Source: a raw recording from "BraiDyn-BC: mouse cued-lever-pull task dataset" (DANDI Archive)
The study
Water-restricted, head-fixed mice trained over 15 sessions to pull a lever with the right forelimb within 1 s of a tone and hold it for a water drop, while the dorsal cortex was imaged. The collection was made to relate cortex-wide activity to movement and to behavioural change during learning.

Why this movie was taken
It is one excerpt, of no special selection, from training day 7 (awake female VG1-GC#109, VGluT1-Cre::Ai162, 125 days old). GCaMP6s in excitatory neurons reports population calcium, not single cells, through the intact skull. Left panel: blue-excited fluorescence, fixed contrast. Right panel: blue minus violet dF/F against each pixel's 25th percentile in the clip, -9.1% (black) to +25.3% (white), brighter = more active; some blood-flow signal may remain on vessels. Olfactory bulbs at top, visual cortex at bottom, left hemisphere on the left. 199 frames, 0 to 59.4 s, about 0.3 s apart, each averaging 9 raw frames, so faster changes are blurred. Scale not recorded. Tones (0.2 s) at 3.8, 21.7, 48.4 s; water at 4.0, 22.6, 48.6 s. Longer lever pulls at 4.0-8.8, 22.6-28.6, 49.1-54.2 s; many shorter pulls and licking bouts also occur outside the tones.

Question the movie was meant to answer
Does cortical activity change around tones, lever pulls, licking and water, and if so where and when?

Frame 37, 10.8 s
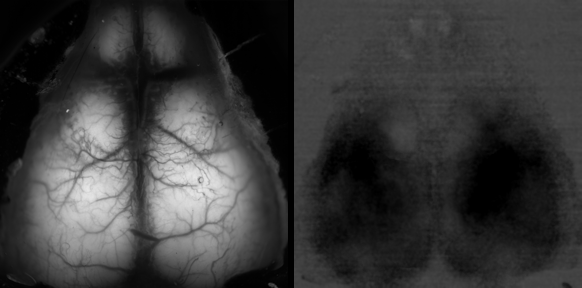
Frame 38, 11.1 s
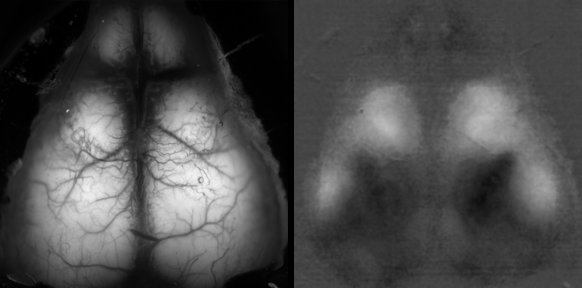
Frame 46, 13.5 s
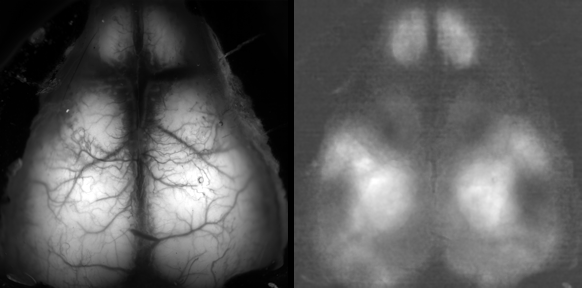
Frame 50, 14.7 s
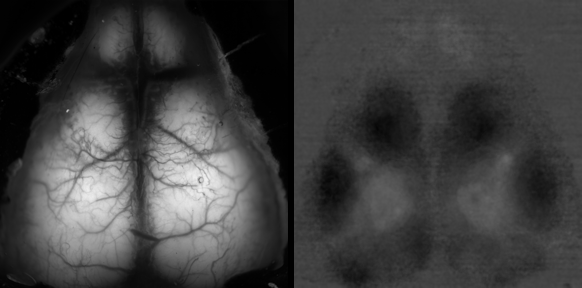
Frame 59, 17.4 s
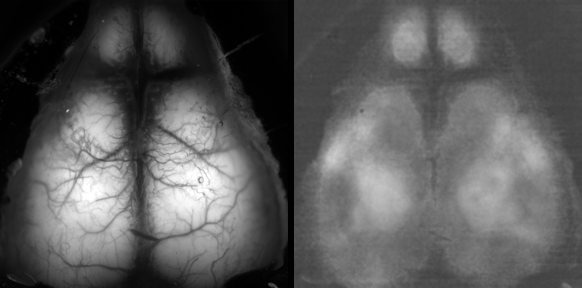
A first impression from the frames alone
A compact, left-biased medial frontal patch often appears out of quiet before the pull or lick, so lateralisation may be clearer before action than during it. Seen: while somatosensory cortex is deeply low, a left medial frontal patch is spared or active at 9.9-10.8 s (bout from 11.2 s) and 55.8 s (bout from 56.4 s), and is stronger on the left at 38.7-39.0 s (bout from 38.9 s). Notes also record a left patch at 48.6 s. By contrast, parietal activity during holds has no steady side bias (right leads at 5.7 and 50.1 s). Inference: premotor preparation of the right forelimb may be contralateral, while later activity is bilateral feedback. Against it, a faint left patch at 1.5 s precedes a burst with no recorded pull or lick until 4.0 s, and the pair is more symmetric at 3.3 and 56.4 s.

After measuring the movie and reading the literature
Left frontal lean before right-paw lever pulls
In one trained mouse, a small patch near the front midline of the brain was slightly more active on the left than on the right in the second before all 17 testable right-paw lever pulls across two sessions, but a second mouse did not show this and a third gave a mixed result.

First, what could not be tested: there is no paw or face video in these clips, clean lick-only onsets on trained days number two, and only three awake mice were opened. The cause of the asymmetry is therefore untested.

Mice here pull a lever with the right paw, so preparation might be expected in the left frontal cortex. The first reader saw a compact left medial frontal patch emerging from quiet before pulls or licks. It is there, probably in secondary motor cortex by position.

I compared a disk on the patch with its mirror image. In the last second before the lever sensor fired, the left exceeded the right at 9 of 9 onsets, against 7 of 12 independent quiet windows (p=0.02). Circular shifting gave p=0.010. In the same mouse on day 11, with the disk fixed in advance, 8 of 8 onsets leaned left, p=0.010, and the patch can be seen. Fifteen of these 17 onsets were uncued. Because each frame averages 0.3 s, I dropped the final frame before onset; 14 of 17 remained positive. The lean survives correction for activity level, rate of change and whole-hemisphere asymmetry, and is present in uncorrected blue fluorescence.

It is a lean, not a one-sided event. Left and right correlate at 0.94 in the main movie, both rise before pulls, and a left-only patch fills 34% of pre-pull frames against 11% of quiet ones. Left patches also come without an imminent pull. On day 11 unequal gain and a few right-heavy quiet periods inflate the contrast.

It does not generalise on this evidence. A second mouse with mostly uncued pulls leaned left at 5 of 12 onsets. A third was mixed, 6 of 8 or 4 of 8 depending on the window, and almost all its pulls followed a tone. In both, the left side leads after onset instead. Day 1 of the main mouse gave one usable pull, so learning is untested.

The interpretation is partly supported. A pre-pull lean in this animal is likely; contralateral paw preparation is one reading, unrecorded early movement or a state change another. "Bilateral afterwards" is not right for this patch, which is right-leaning after 12 of 17 onsets. Lateralisation is not larger before action either, since somatosensory asymmetry is far bigger, only inconsistent in sign.

The nearest paper opened, PMC9671502, shows cortex-wide change before self-initiated right-paw pulls, without a left-minus-right frontal time course in the passages read. What is left as new is small: a timed lean in one mouse. Whole sessions of all 25 mice, with paw video and lick-only onsets, would decide.

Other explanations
1. Undetected asymmetric movement before the lever sensor fires (paw reach, whisk, posture), or a general arousal/state transition: not excluded, about 30%. For: paws and nose move before lever onset in the source paper's example session; left patches at 1.5, 2.7 and 18-19 s have no matching pull onset to prepare.
2. Unequal gain of the two sides: day-11 slope 0.71, main 0.93, so low-activity frames lean left. It explains part of day 11. Against: level-matched pre-quiet difference stays +0.6 and +1.8. About 12%.
3. Fixed side bias or window optics: quiet already leans left in the main movie (7 of 12 independent windows; 72% of overlapping ones). Against: sign changes with behaviour. About 10%.
4. Blood flow or vessels: right ROI is darker (128 vs 176 grey levels). Raw blue agrees, but raw blue contains blood-flow signal too. Under 10%.
5. Processing. Averaging 9 raw frames (0.3 s) could leak onset activity into the last pre frame: dropping it weakens the effect (9 to 7 of 9; 8 to 7 of 8) but does not abolish it. The clip's own 25th-percentile baseline moves the zero of L-R, so "positive" counts depend on it; pre-versus-quiet and pre-versus-post comparisons do not. Choosing a 1-minute excerpt limits counts. No mirror-axis choice within +-3 px changed the result.
6. Left leading right within one shared event: lag only 0.02-0.04 s, also in mice without the lean; survives derivative removal. About 5%.
7. Chance: the main ROI was chosen after seeing the frames; pulls recur quasi-regularly, so the shift null is weak.

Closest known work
Nearest: PMC9671502 (opened, passages). Mice pulling a lever with the right paw at will under wide-field imaging; upcoming pulls decoded seconds ahead, best from limb somatosensory then motor cortex. Same: cortical change before self-initiated right-paw pulls. Differs: medians shown for left-hemisphere ROIs and decoding from bilateral activity; no left-minus-right medial frontal time course in the passages read. That index, with its reversal after onset, is what is left as new here.
PMC6510533 (opened, passages): M2 less bilateral during task engagement, visual task; a correlation, not a lean timed to action.
PMC6620387 (opened, passages): rat M1/M2 neurons prefer contralateral forelimb movement; spikes, not pre-movement maps.
PMC13104950 (opened, passages): average fl-M1/fl-M2 activity not strongly lateralised in one-handed food handling.
PMC10620095 (opened, passages): preparatory activity for directional licking in ALM; other effector and area.
PMC12307678: source, opened.

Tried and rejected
- Mirror axis +-3 px, other disks: kept in medial frontal ROIs, weaker farther back (150,115; p=0.09), absent in somatosensory ROIs.
- Duplicate frames, saturation, image shift: none that matter.
- Violet subtraction as cause: rejected, raw blue agrees.
- Misplaced ROI in the other mice: scanned 7 x 6 positions. GC#117 has no position with p<0.05. GC#53 has a weak, displaced lean at lateral and posterior edges of the scan (best p 0.03-0.04, up to 8 of 8 onsets), uncorrected for 42 positions, while at the planned ROI its pre vs quiet windows differ (p=0.02) because its quiet windows lean right (7 of 34 positive). Its raw blue shows the opposite sign (-0.87). Hence "mixed", not "absent".
- Day 1: one eligible onset, -1.39.
- Further literature searches refused, allowance used.

